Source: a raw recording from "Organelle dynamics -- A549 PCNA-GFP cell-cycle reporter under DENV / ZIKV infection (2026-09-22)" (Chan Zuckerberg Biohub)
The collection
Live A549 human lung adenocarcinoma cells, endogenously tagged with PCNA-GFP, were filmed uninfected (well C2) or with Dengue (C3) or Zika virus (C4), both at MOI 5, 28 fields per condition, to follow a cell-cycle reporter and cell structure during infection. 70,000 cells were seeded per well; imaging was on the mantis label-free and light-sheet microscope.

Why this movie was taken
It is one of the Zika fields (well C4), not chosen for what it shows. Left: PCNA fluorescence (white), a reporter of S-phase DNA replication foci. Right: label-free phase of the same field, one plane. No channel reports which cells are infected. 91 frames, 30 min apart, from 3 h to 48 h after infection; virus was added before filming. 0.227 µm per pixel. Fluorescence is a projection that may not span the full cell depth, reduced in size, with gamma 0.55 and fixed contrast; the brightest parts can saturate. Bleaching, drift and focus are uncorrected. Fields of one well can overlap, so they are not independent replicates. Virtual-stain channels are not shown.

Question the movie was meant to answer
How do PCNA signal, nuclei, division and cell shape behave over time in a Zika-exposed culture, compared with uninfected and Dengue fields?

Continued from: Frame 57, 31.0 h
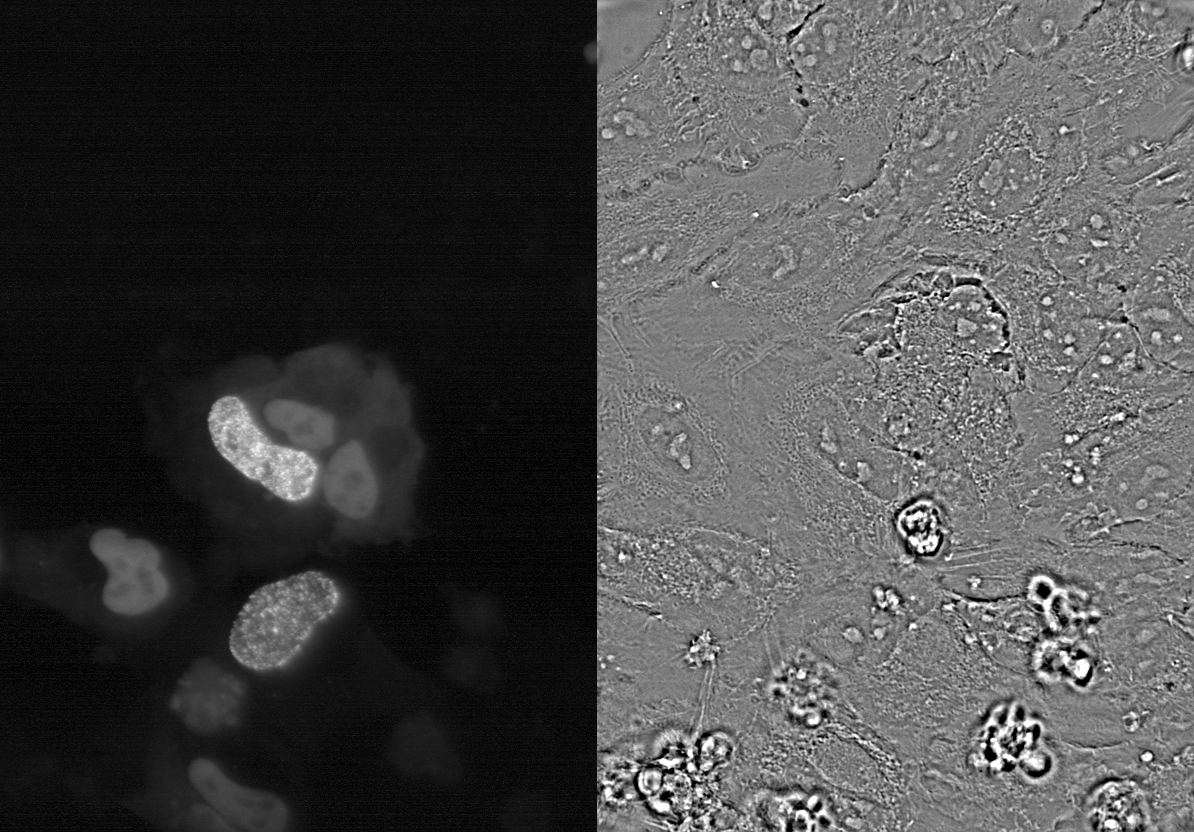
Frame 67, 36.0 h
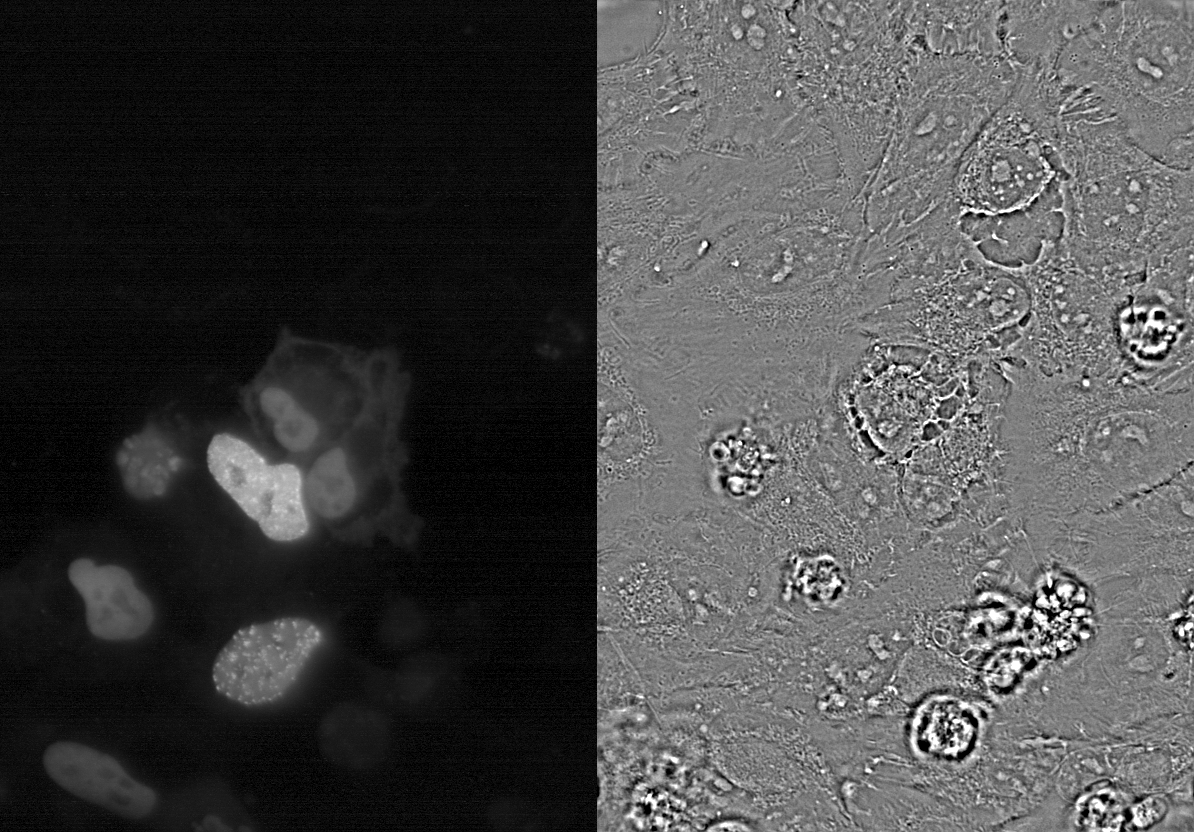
The cell with the strongest PCNA appears to finish S phase before the nucleus that began eight hours earlier. Its foci thin by 33.5 h and only scattered points remain by 34.5 to 36.0 h, around dark nucleoli; saturation may hide faint foci. Replication therefore lasted about 12 h, and the cell is probably in G2. The older nucleus builds large late-S clusters through 35.5 h and looks smoother at 36.0 h, when clamps may be unloading, though a change of focus could contribute. At about 22 h its S phase is now long, against 16 to 17 h in two uninfected cells. The delay lies in the late stage, since those cells cleared their coarse clusters within about 2 h and this one has held them for about 5 h.

The labelled group contracts. Its upper cell draws a thick, scalloped margin around its nucleus, and by 34.5 h round hollows open in its cytoplasmic PCNA inside a frilled rim. Because signal encloses them, vacuoles fit better than simple retraction of the edge, though overlap with an unlabelled neighbour is not excluded. A clear pocket also opens below an unlabelled cell by 34.5 h.

Another unlabelled cell blebs by 32.5 h and does not re-spread, probably dying. A dim, spotted PCNA corpse seems to detach and drift across survivors. No division is evident, and Zika cannot be assigned.

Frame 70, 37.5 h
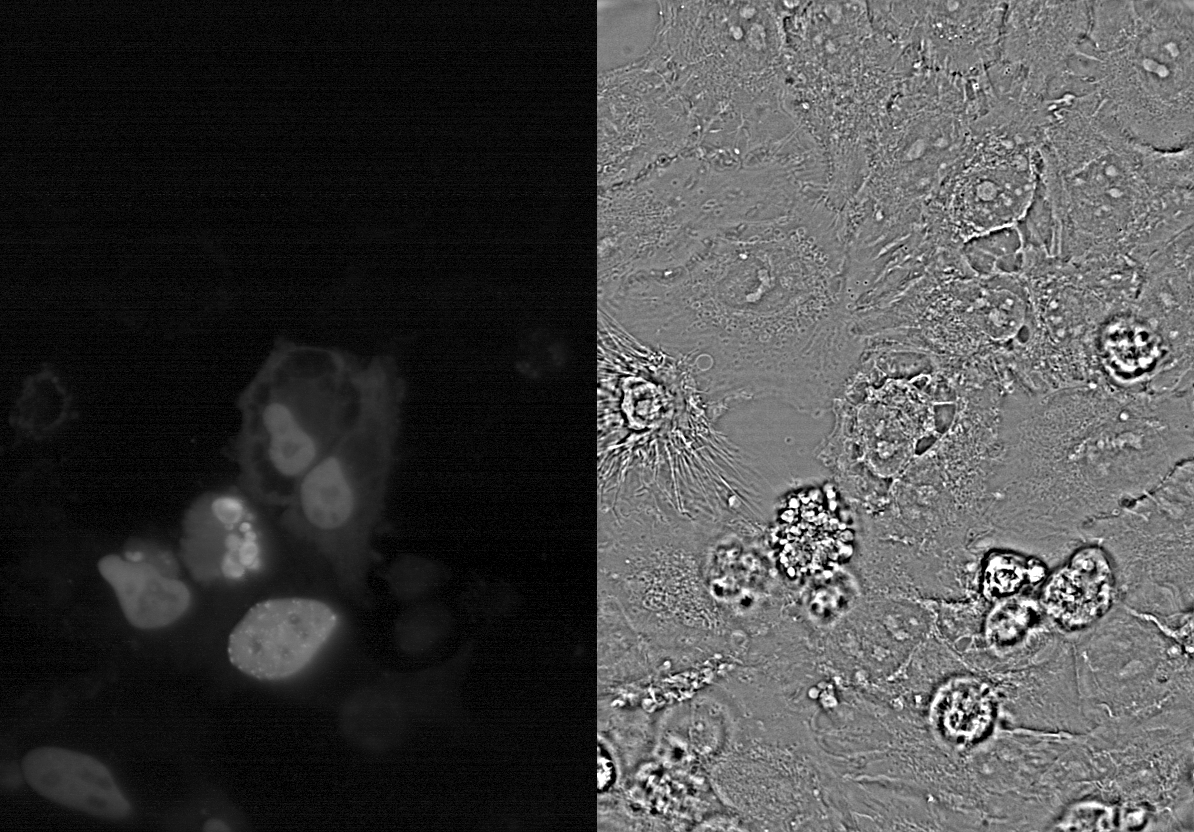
The cell with the strongest PCNA dies shortly after apparently finishing S phase, probably by apoptosis from G2. At 36.5 h its nucleus is shorter and rounder while the cell blebs; by 37.0 h it is a rounded mass with PCNA split between a dim body and a few bright clumps. By 37.5 h these are separate globules of unequal size, with no metaphase bar or daughters. Caspase-driven nuclear fragmentation would produce this, so completing replication did not protect it.

The older S-phase nucleus still carries PCNA points, many at the rim, so it has not finished replicating. They look small and faint against an even nucleoplasm, but the image is softer here, so how many clamps have come off cannot be judged.

The dim corpse drifts onto a neighbouring nucleus, so the spots there are debris, not new micronuclei. The clear pocket below the unlabelled cell partly closes, as a reversible opening would. In the labelled upper cell, however, hollows remain in the cytoplasmic PCNA around the nucleus, so vacuolation there persists. At the layer's left, an unlabelled cell contracts onto retraction fibres by 37.5 h; mitosis, transient contraction or death remains open, and Zika cannot be assigned.

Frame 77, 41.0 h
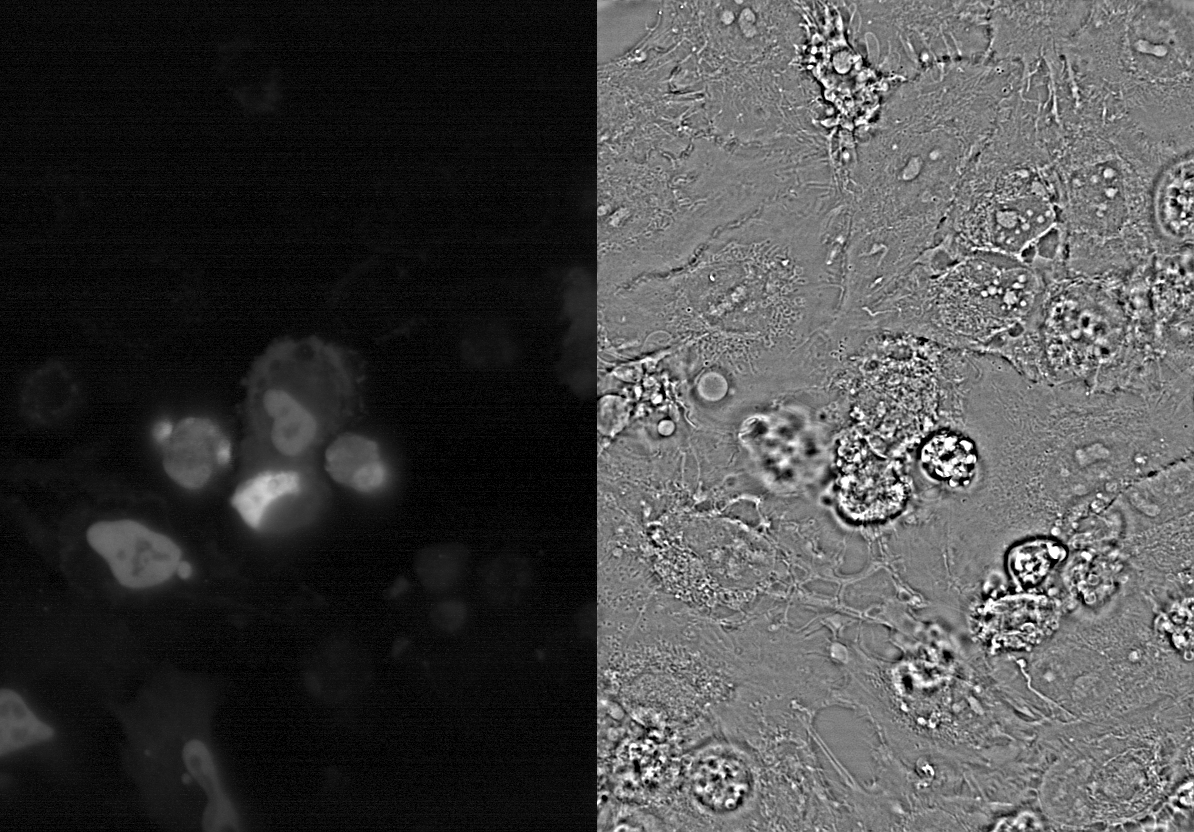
The older S-phase cell finishes replication, then collapses within half an hour. Its foci are numerous and crisp at 38.0 h. They then dwindle to a smooth nucleoplasm with dark nucleoli by 40.5 h, ending about 26 h of S phase, against 16 to 17 h in two uninfected cells. By 41.0 h the cell is a blebbing mass, its PCNA packed into a crescent, with no metaphase bar or daughters. Apoptosis is probable. It is the second cell to die soon after S phase, but two cases cannot show that G2 is vulnerable.

In the central labelled pair, the sisters born at 13.5 h, the lower cell also dies: smooth at 39.0 h, blebbing with uneven PCNA by 40.0 h, then a compact ball. It never showed replication foci in some 26 h, so it probably died in a prolonged G1, and death is not confined to cells leaving S phase. The upper sister keeps its nucleus while its cytoplasm contracts.

The unlabelled cell left open at 37.5 h shrivels without dividing, probably dying, and another at the upper edge blebs by 40.0 h. Loss is now widespread and no division is evident, but Zika remains unproven as the cause.

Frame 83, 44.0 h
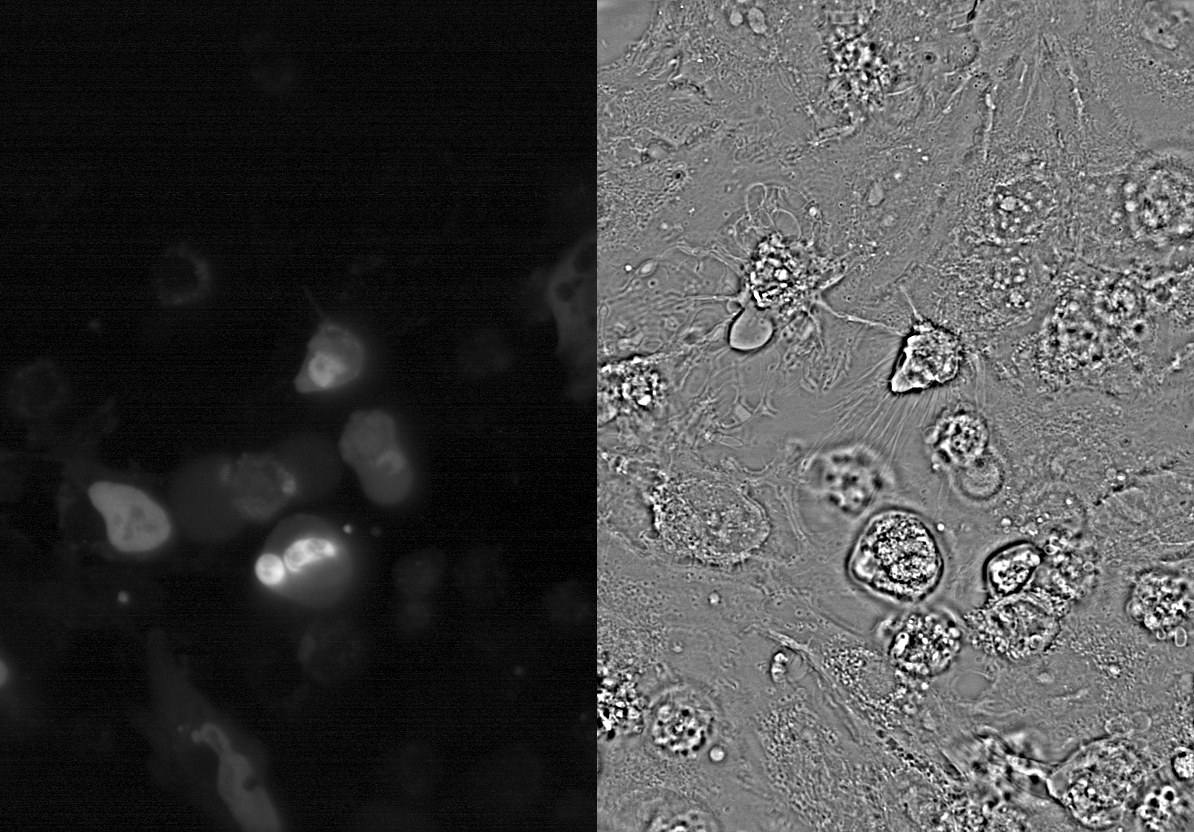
The last cell of the central labelled pair dies, and the older corpses begin to lose their membrane barrier. The pair's upper cell still has a smooth nucleus with nucleoli at 43.5 h. By 44.0 h it has shrunk to an angular, thick-edged body on retraction fibres, with its PCNA in uneven clumps. Apoptosis is likely, since its cytoplasm had been contracting for hours. Like its sister it showed no replication foci since their birth at 13.5 h, some 30 h in an apparent G1; daughters in two uninfected fields entered S phase about 10 to 24 h after division.

The former slow S-phase cell splits its PCNA crescent into clumps and a separate globule by 41.5 h, then swells into a sphere by 42.0 h and stays there. Two other corpses grow pale balloons, from 43.0 h and by 43.5 h, with weak PCNA filling them. This fits secondary necrosis, when dead cells not cleared by phagocytes take up water.

An unlabelled neighbour contracts at 42.0 h, blebs, and carries a large balloon by 44.0 h. Others contract at the lower border. The left labelled nucleus, a daughter of the 17.0 h division, stays smooth once drifting debris leaves it, and the bent lower nucleus is intact. No S-phase foci or divisions are evident; Zika is still unproven as the cause.

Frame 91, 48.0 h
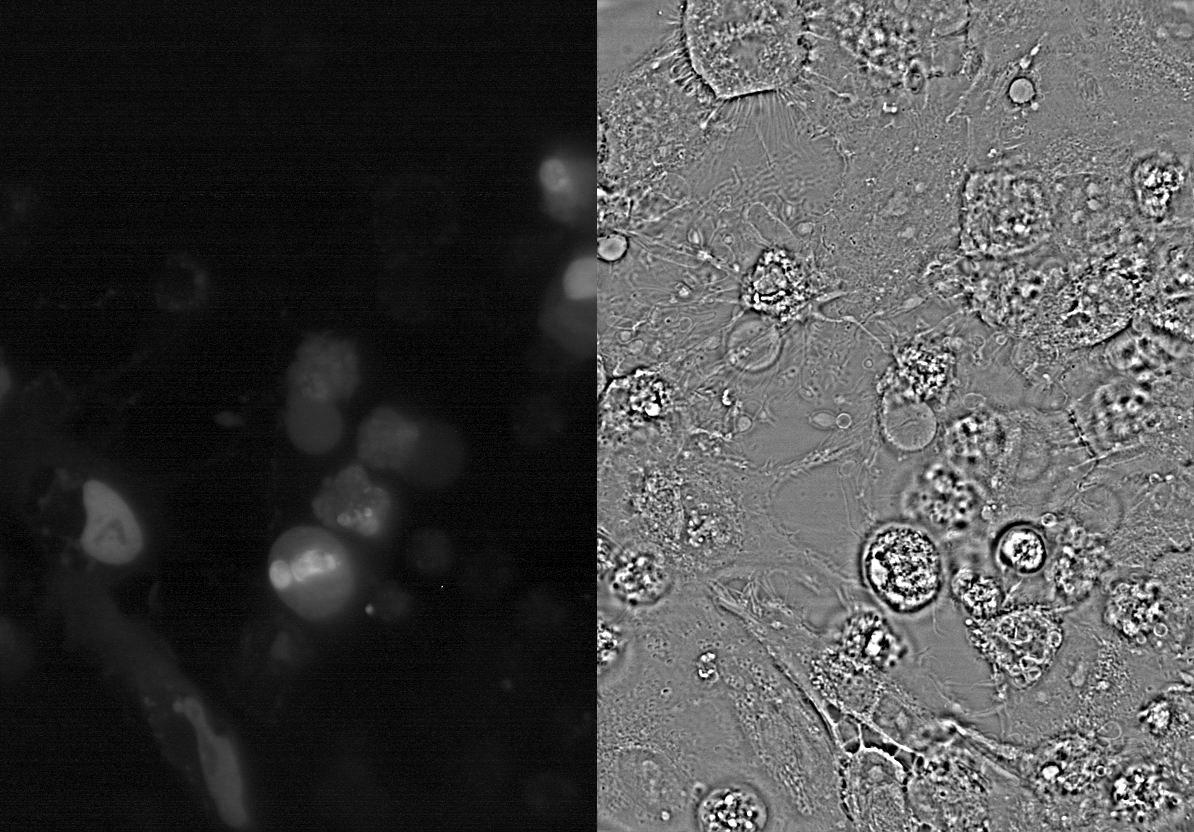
The latest dead cell moves from apoptosis toward secondary necrosis within about 3.5 h. By 44.5 h the pair's upper cell holds PCNA in a rounded, probably nuclear body. A balloon below it already holds dim PCNA by 46.5 h; by 47.5 h the body is gone and the balloon is evenly filled, as if the protein had leaked from the nuclear remnant but stayed behind the blister's membrane. In the swollen former S-phase cell, the globule dims by 45.5 h while the surrounding sphere brightens, suggesting similar internal leakage. Pale balloons beside the spotted corpse fade by 47.5 h, probably by rupture or leakage.

An unlabelled survivor among the corpses probably divides. At 45.0 h it has drawn in onto retraction fibres around a central chromosome band, as at metaphase; by 45.5 h it is flat again, and a new border crosses its former area by 46.0 h. Daughter nuclei are not clear, so division is likely rather than shown.

At the layer's right, labelled cytoplasm gives way to two compact PCNA bodies by 47.0 h; the clumped, rounded form of the upper one favours death, but the border hides the rest. Two smooth labelled nuclei persist, and an unlabelled cell with a ruffled margin moves in from the upper edge. The nucleus at the layer's left, born at 17.0 h, has gone 31 h without visible S-phase foci. Labelled cells have stopped cycling here, but death and occasional mitosis coexist in the layer.

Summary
A549 cells spread by actin-driven lamellae, replicate their DNA and divide, with PCNA marking each step: foci while clamps work, smooth nucleoplasm in G1 or G2, and signal throughout the cell once the nuclear envelope opens. Until about 23 h the culture cycled normally to the eye. Unlabelled cells divided at about 7, 9, 12, 18.5 and 22 h. The two nuclei replicating at 3 h showed coarse late-S foci, lost them by 12.5 and 14.5 h, and their cells divided by 13.5 and 17 h. Other cells entered S phase at about 14 and 22 h, while the gap largely closed. From 23.5 h cells blebbed, contracted and broke their PCNA into patches without forming daughters, probably by apoptosis. Death spread through the lower layer by 31 h and more widely by 41 h, while the last S-phase nuclei still finished replicating. Later, some corpses swelled or ballooned, consistent with secondary necrosis. Mitosis became rare but probably not absent: unlabelled cells contracted around a chromosome band at 25.5 and 45 h.

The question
Partly. This culture shifts from spreading, replication and division (3 to 23 h) to widespread death with few divisions. Three uninfected fields, imaged alike, kept replicating and dividing to 48 h, became more confluent and had only scattered deaths. One Dengue field and a second Zika field also collected rounded corpses. By 48 h rounded or blebbing bodies covered about 9% of this field, 5 to 6% of those two and 2 to 5% of the uninfected fields, where vacuolated and dividing cells add to the count. Labelled area fell in the infected fields but held or rose in the uninfected. Light exposure alone is therefore unlikely to explain the loss. Still, each condition is one well, few fields were compared, death looks alike with both viruses, and no marker shows which cells were infected.

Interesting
1. One cell took about 26 h to complete S phase, against about 16 to 17 h in two uninfected cells and 12 h in a neighbour. Its fine-focus stage (16 h) was near their 14 to 15 h; its coarse late-S stage lasted about 9 h instead of 2. Limited nucleotides fit poorly, since low hydroxyurea held HeLa cells in early-like patterns (PMC3447815). It and the neighbour died soon after their foci vanished, so failing cells may stall late. EdU pulses, γH2AX and more tracked cells would test this.

2. Daughters did not start another round. Both sisters born at 13.5 h stayed smooth until they died at 40 and 44 h, and one born at 17 h was smooth at 48 h. Five daughters in two uninfected fields gained foci 10 to 24 h after division. A G1 arrest by infection, interferon or stress is possible; only three cells were followed long enough. p21 and viral antigen staining would help.

3. Dying cells appear to lose compartments in sequence: PCNA fills a balloon while its nuclear body disappears (44.5 to 47.5 h). The nuclear remnant may leak before the plasma membrane fails. Confidence is moderate; a membrane-impermeant DNA dye, a caspase reporter and a nuclear-envelope marker would order these steps.

